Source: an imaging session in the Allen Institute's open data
# Seen but not licked: inhibitory neurons of visual cortex in a mouse that runs before it answers

Judged by its licks, this mouse was poor at its task. It had to lick when a flashing picture changed, and it missed about six changes in ten. Yet the inhibitory neurons of its primary visual cortex responded just as strongly to the changes it missed as to those it caught. Its feet also gave it away. From rest, it started running after 39 of 40 changes, against half of repeats, typically within a quarter of a second. The lick followed about a second later, usually too late for a reward.

This habit of resting, dashing and licking supplied hundreds of switches between stillness and movement, and these help to separate the signals that inhibitory cells carry. The cells gave a brief, widely shared burst when the picture changed. Beneath it they built up a slow calcium pattern specific to the picture being repeated. Movement drove them on two time scales, mixed differently at different depths.

## The circuit and the experiment

Inhibitory neurons set how strongly and for how long cortex responds. Other work divides them into families. Parvalbumin cells inhibit the bodies of excitatory neurons, somatostatin cells inhibit their dendrites, and VIP cells mainly inhibit other inhibitory cells. Here all families were targeted together with the calcium indicator jGCaMP8s, so no cell's family is known.

The animal was a seven-month-old male, head-fixed on a running wheel under a two-photon microscope, at a late training stage of the Allen Institute's change-detection task. One of eight natural images appeared for 0.25 s, followed by 0.5 s of grey, and repeated until another replaced it. A lick within about 0.75 s of a change earned water, while early licks postponed the change. The task lasted an hour, with five minutes of grey screen on either side and a film at the end.

Of 748 cell bodies imaged, 459 were distinct cells with a clear signal of their own. They lay in seven planes, each 400 µm across. The 232 "upper" cells, at 108–202 µm, were roughly in layer 2/3. The 227 "deep" cells, at 256–401 µm, probably reached into layer 4. Response sizes are percentages of a cell's mean brightness above the neuropil, the surrounding mesh of labelled axons and dendrites. All measurements come from this one session.

## 1. Many misses were late answers

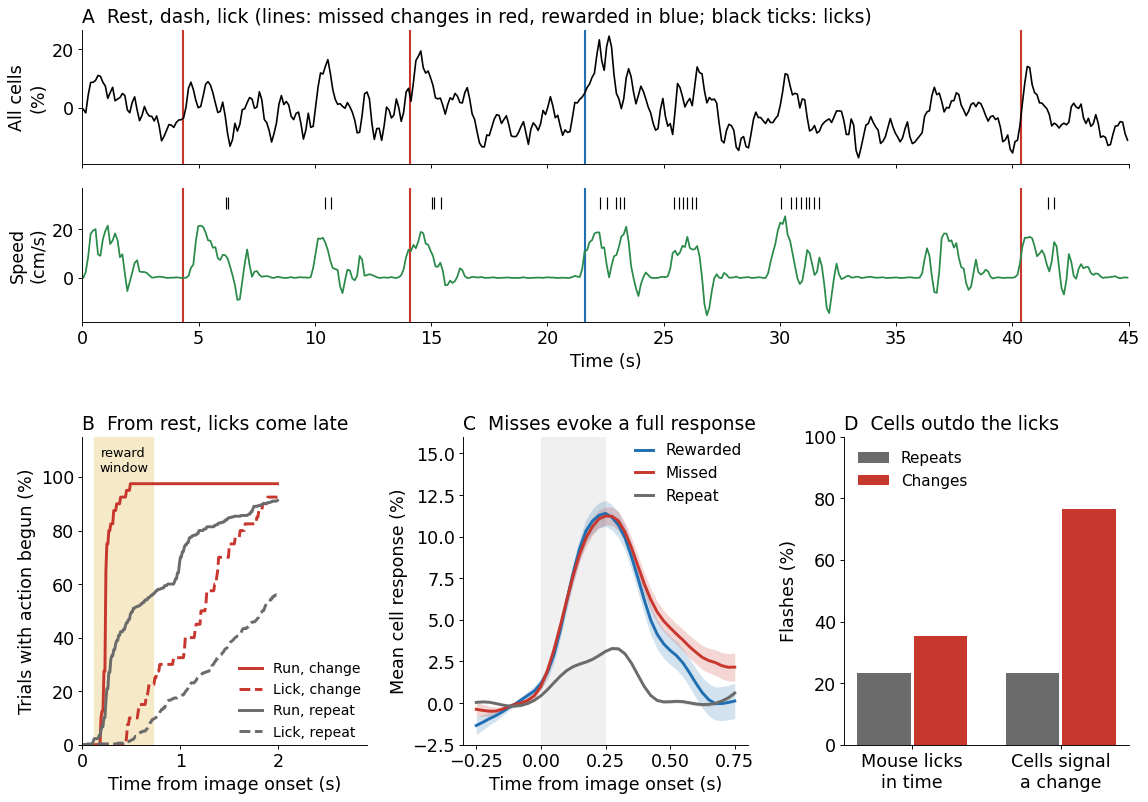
For most of the hour the mouse repeated one routine (panel A). Bouts of licking came a median of 4.6 s apart, whether or not anything had changed. Of 269 dashes begun from rest without a recent change, 89% led to a lick within 2 s, with a median delay of 1.0 s. Ordinary flashes set the moment of departure: 48% of dashes began 0.20–0.35 s after an image appeared, against 20% expected by chance.

The mouse earned water on 69 of 179 changes. When it had not licked for three seconds, it licked in time after 35% of changes and 23% of repeats, a reliable but small difference. With the deadline stretched to 1.5 s, the figures become 75% and 45%.

The running wheel showed more. A resting mouse moved within half a second of 39 of 40 changes, at a median of 0.23 s, compared with half of comparable repeats (panel B). Its first lick came at a median of 1.23 s, and only nine of those 40 changes were rewarded. A mouse that was already running braked instead. On missed changes it slowed from 17 to 10 cm/s within half a second, whereas on repeats it slowed only from 18 to 16.5.

Visual information therefore reached the motor system on many trials scored as failures. A plausible guess is that dashing had been rewarded along with licking and had become part of the answer, although from a standing start it used up the time allowed.

## 2. Inhibitory cells announce a change whether or not it is rewarded

A repeated image drove the population weakly, by 2.8% on average. It reliably excited 42% of upper cells and 64% of deep cells (over three quarters of each if less neuropil is discounted), and suppressed 6% of all cells. A changed image evoked 9.6%. The response was larger to changes in 85% of cells, reliably so in 136, and reliably smaller in just one. Most of the extra response was gone by the second showing.

Upper cells went from 2.1% on repeats to 9.8% on changes, a 4.6-fold increase. Deep cells went from 3.5% to 9.5%, a 2.7-fold increase. The upper circuit thus drew the sharper contrast between the new and the recently seen.

The outcome of the trial made no detectable difference (panel C). Rewarded changes evoked 9.5% and missed changes 9.7%, with an uncertainty of 1.6 points on the difference. No single cell reliably separated them in this early response. Many rewards were probably lucky, but even the 34 changes that drew no lick for 2 s evoked 9%. The population's first quarter of a second was enough to detect 77% of changes on held-out trials, when allowed the same false-alarm rate as the mouse (panel D). It detected 78% of the changes the mouse caught and 76% of those it missed.

Movement accounts for little of this. When a change and a repeat both launched a dash at about the same delay, the cells responded by 11.6% and 4.5% respectively. In a running mouse, where changes caused braking, the figures were 9.4% and 3.6%.

The probable mechanism is adaptation of the cells' excitatory input. Repetition would weaken the pathways carrying one image, while a different image arrives through rested ones. In other work, a network with depressing synapses reproduced both the cortical responses and the errors of mice in this task (Hu and colleagues, 2021, PLoS Computational Biology). Inhibitory cells that pool many such inputs would burst at almost any change. What separated a hit from a miss here probably lay downstream, in the timing of the action.

## 3. Each image builds a standing calcium pattern that spans the grey gaps

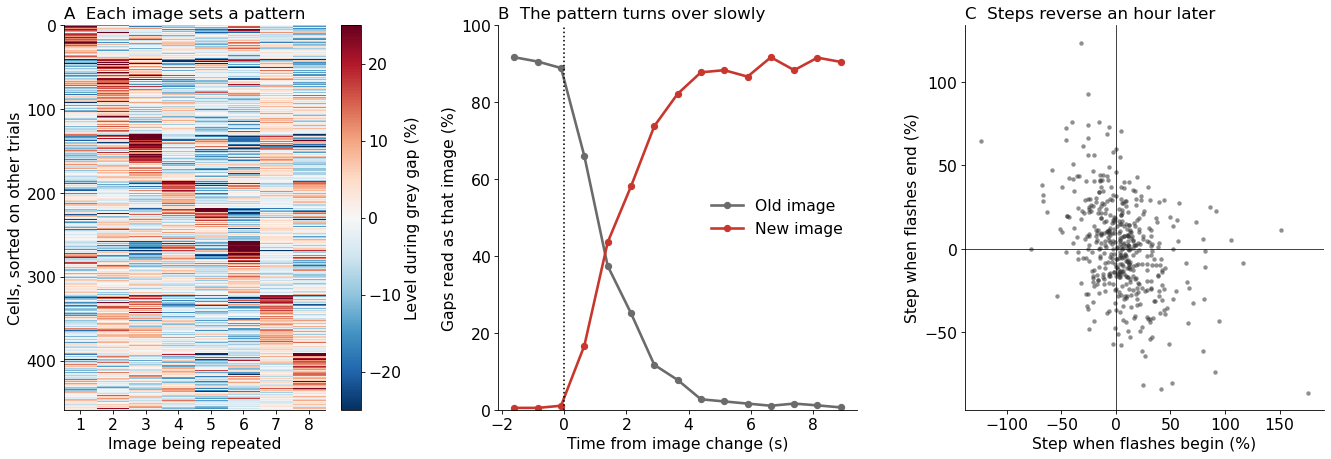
The small response to each repeat conceals a much larger signal. As an image repeated, each cell settled at a level that depended on which image it was, and stayed near that level while the screen was grey (panel A). Late in the gap, 391 of the 459 cells (85%) distinguished the images. Among them, the median difference between the best and worst image was 20% on independent trials, about seven times the average response to a flash. Some cells rose while others fell, so the population mean differed by less than five points between images.

A single 0.2 s sample of grey-screen activity identified the image 90% of the time, where chance is 12.5%. That is nearly as good as the 93% reached while the image was on the screen. Upper cells alone gave 80% and deep cells 78%. Running and licking by themselves gave only 16%, and discounting them left the cells at 89%.

The pattern was slow to turn over (panel B). In the first gap after a change, the population still indicated the old image on 66% of trials and the new one on 17%. The two drew level around the second gap, and the replacement had a time constant of 1.8 s. For about a second, then, the cells' calcium carried both the fact of a change and the identity of what had gone before.

If the pattern reflects sustained firing, it could serve as the reference against which a new image is compared. But calcium outlasts spikes, and the timing fits a simple build-up from brief responses. Each flash topped the pattern up, and it then sagged by nearly a fifth before the next, about what its slow decay predicts. The change burst fell by half in about 0.2 s, which argues against a uniformly sluggish indicator but does not exclude a slower tail. The session establishes a lasting image-specific calcium signal. Persistent firing remains a guess.

## 4. Starting and ending the task rearranges which cells are active

Cells also stepped to new levels when the flashes began, and again when they stopped an hour later. From the minute before to the minute after, upper cells fell by 15% at the start and rose by 27% at the end. However, the mouse slowed from 19 to 7 cm/s at the start and sped up from 4 to 18 cm/s at the end. Movement explains only part of the steps. With it taken into account, upper cells were still roughly 10% more active on grey over spans of several minutes, whereas deep cells differed by only a few points.

Individual cells shifted further, up or down, by an average of 22% at each boundary, against 9% at arbitrary moments within the task. The second step tended to undo the first, with a correlation of −0.40 across cells (panel C above). Over several minutes, about a fifth of cells, mostly upper ones, clearly preferred grey at both boundaries. Another 5–10% preferred the task, and hardly any stepped clearly the same way twice.

The flashing sequence therefore seems to change which inhibitory cells are active, and to quieten the upper ones modestly. Other work found that familiar images suppress VIP cells (Garrett and colleagues, 2020, eLife), making them candidates for the cells that prefer grey. Each boundary occurred only once, so visual drive, arousal and task engagement cannot be told apart.

## 5. At rest, the response to two of the images collapses in mid-flash

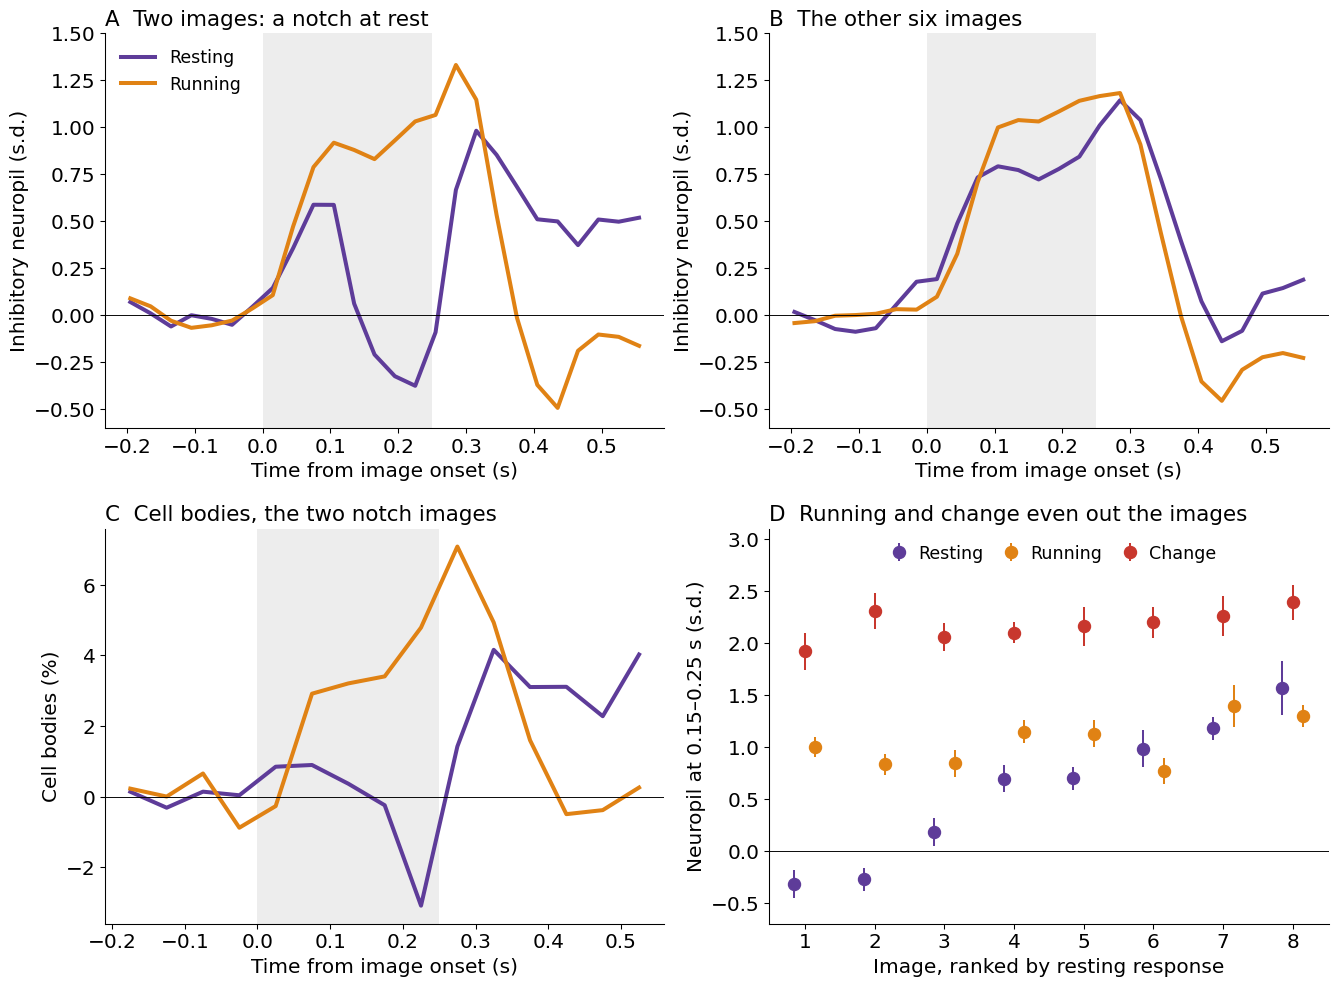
The deep neuropil pools many inhibitory processes and shows timing more cleanly than single cells do. In a running mouse, any repeated image raised it to a plateau within about 0.1 s. When the image ended, the signal fell quickly and undershot its baseline about 0.2 s later.

At rest, two of the eight images did something different (panel A). Activity peaked at 0.09 s, dropped below baseline at about 0.2 s with the image still on the screen, and rebounded at 0.32 s. Late in the flash it stood at −0.3 standard deviations of the neuropil signal during rest, against +0.9 during running. Running gave the higher value in all 18 series of repeats that contained both states. Deep cell bodies showed the same reversal more noisily, at −1.8% and +3.8% (panel C).

The other six images, taken together, gave +0.8 at rest and +1.1 in running, though one of them was also weak at rest (panels B and D). The two notch images were singled out after the fact, but the neuropil dipped for both in the early and the late part of the session. A change abolished the notch. Every image then evoked between 1.9 and 2.4, and none of the nine changes to a notch image that found the mouse at rest produced a dip.

Running thus did more than scale the visual response. For particular images it reversed the sign of the later part. The two peaks, about 0.23 s apart, resemble one cycle of the roughly 5 Hz oscillation that familiar stimuli evoke in mouse visual cortex (Gao, Lim and Chubykin, 2021, Journal of Neuroscience). Since inhibitory activity itself fell, the notch may be a brief withdrawal of excitation from the local network, which arousal or a fresh stimulus prevents. The resemblance is incomplete, however. No clear third peak followed, the rebound could be a response to the image ending, and the published oscillation persists during movement.

## 6. Inhibitory cells stir just before a dash

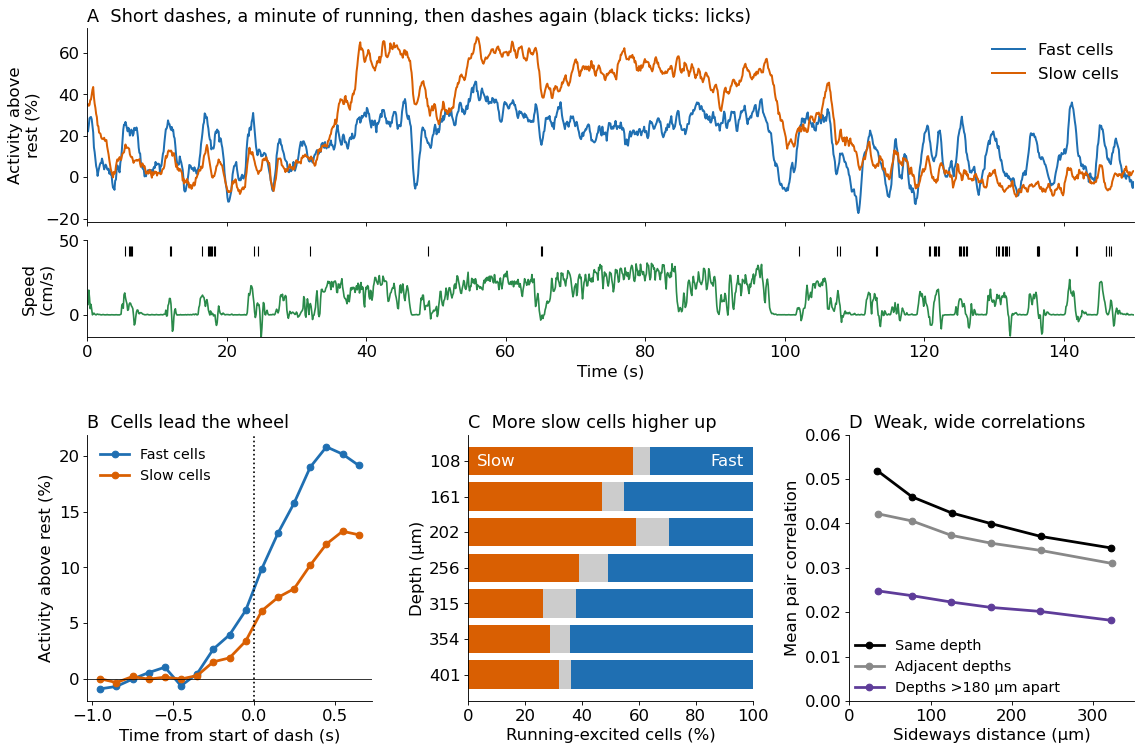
Dashes reliably excited 341 cells, or 74%, spread over all depths. Forty cells appeared suppressed, but fewer than ten dimmed outright, nearly all in the two shallowest planes. The rest merely brightened less than their surroundings.

The rise began about 0.2 s before the wheel turned, relative to the same moment after the same image when the mouse stayed still (panel B). The cells that tracked movement most promptly were up by 4% over the last 0.2 s of stillness and peaked at 21% half a second into the dash. Flashes were not required. Twenty-eight dashes on the grey screen raised the population by 9%, compared with 11% in the task, and recruited broadly the same cells (correlation 0.54).

The cells gave little earlier warning. Their activity before a flash hardly predicted whether that flash would launch a dash, scoring 0.55 on a scale where 0.5 is chance and 1 is perfect. They probably receive a motor or arousal signal once the action is under way elsewhere in the brain, although a shift of posture before the wheel moved could contribute. Their broad recruitment agrees with earlier evidence that locomotion can excite all three major inhibitory families (Pakan and colleagues, 2016, eLife).

## 7. Some cells follow each dash, and others follow a long run

Occasionally the mouse dropped its routine and ran continuously, for about six minutes in all. These spells exposed two ways of following movement (panel A). Of 338 cells whose activity grew with running, 162 were fast, best reflecting the last half second or less. Another 146 were slow, reflecting the last two seconds or more, most often about four. Thirty lay between. Cells largely kept their time scale from the early to the late part of the task (rank correlation 0.73).

At similar speeds, fast cells rose by 22% in a dash and 21% in a sustained run. Slow cells rose by 10% in a dash and 30% or more in a sustained run. Slow cells made up 54% of the running-excited upper cells but only 28% of those below 300 µm (panel C). That gradient held among the brightest cells, which are the least affected by neuropil.

Slower calcium handling is unlikely to be the whole explanation. The change burst fell by half within 0.3 s in both groups, if somewhat sooner in fast cells, and their image patterns turned over at nearly the same rate. Slow cells may partly follow a drift away from the task. The mouse caught about a quarter of changes during long runs, against four in ten otherwise, and high slow-cell activity weakly predicted a miss (0.60, where 0.5 is chance).

The two groups may weight different inputs. In other work, noradrenergic axons in cortex track rapid changes in arousal, while cholinergic axons stay active through locomotion (Reimer and colleagues, 2016, Nature Communications). Inhibitory subtypes also differ systematically in their cholinergic receptors and their dependence on brain state (Bugeon and colleagues, 2022, Nature). A reasonable guess is that slow cells are rich in the superficial, acetylcholine-sensitive types, including VIP cells, while fast cells include parvalbumin cells that follow local excitation.

## 8. Neighbours share fluctuations widely but keep their own image preferences

Apart from their responses to the images, pairs of cells had a mean correlation of only 0.06. However, about two thirds of a typical cell's variation was imaging noise, and allowing for it raises the figure to about 0.2. Running and licking accounted for roughly half. The remainder, with noise left in, declined gently with distance (panel D). It was 0.048 for cells within 80 µm at the same depth, and still 0.037 at 180–300 µm. Cells lying above one another but more than 180 µm apart in depth had a correlation of 0.024. That is little evidence for separate layers, since cells below 300 µm correlated hardly better among themselves, and the contrast shrank when less neuropil was discounted.

Standing image preferences showed almost no map. A cell's preferences correlated at 0.80 with its own on other trials, but at only 0.09 with those of close neighbours and 0.07 with those of cells 180–300 µm away. If each inhibitory cell simply averaged the excitatory cells around it, neighbours should look much more alike. These cells probably share a broad input carrying movement and arousal, while each draws on its own selection of visual inputs.

## What the session adds up to

In this mouse, the inhibitory population reported that the picture had changed, which picture had been repeating, and whether movement was brief or sustained. The change signal was intact on failed trials, and the wheel showed that the animal often reacted to those changes. Licks alone would have badly underestimated what it saw. The main open question is whether the standing image pattern consists of spikes that go on inhibiting the circuit through the grey gaps, or of calcium left behind by earlier ones. Electrical recordings from identified cells could settle it.

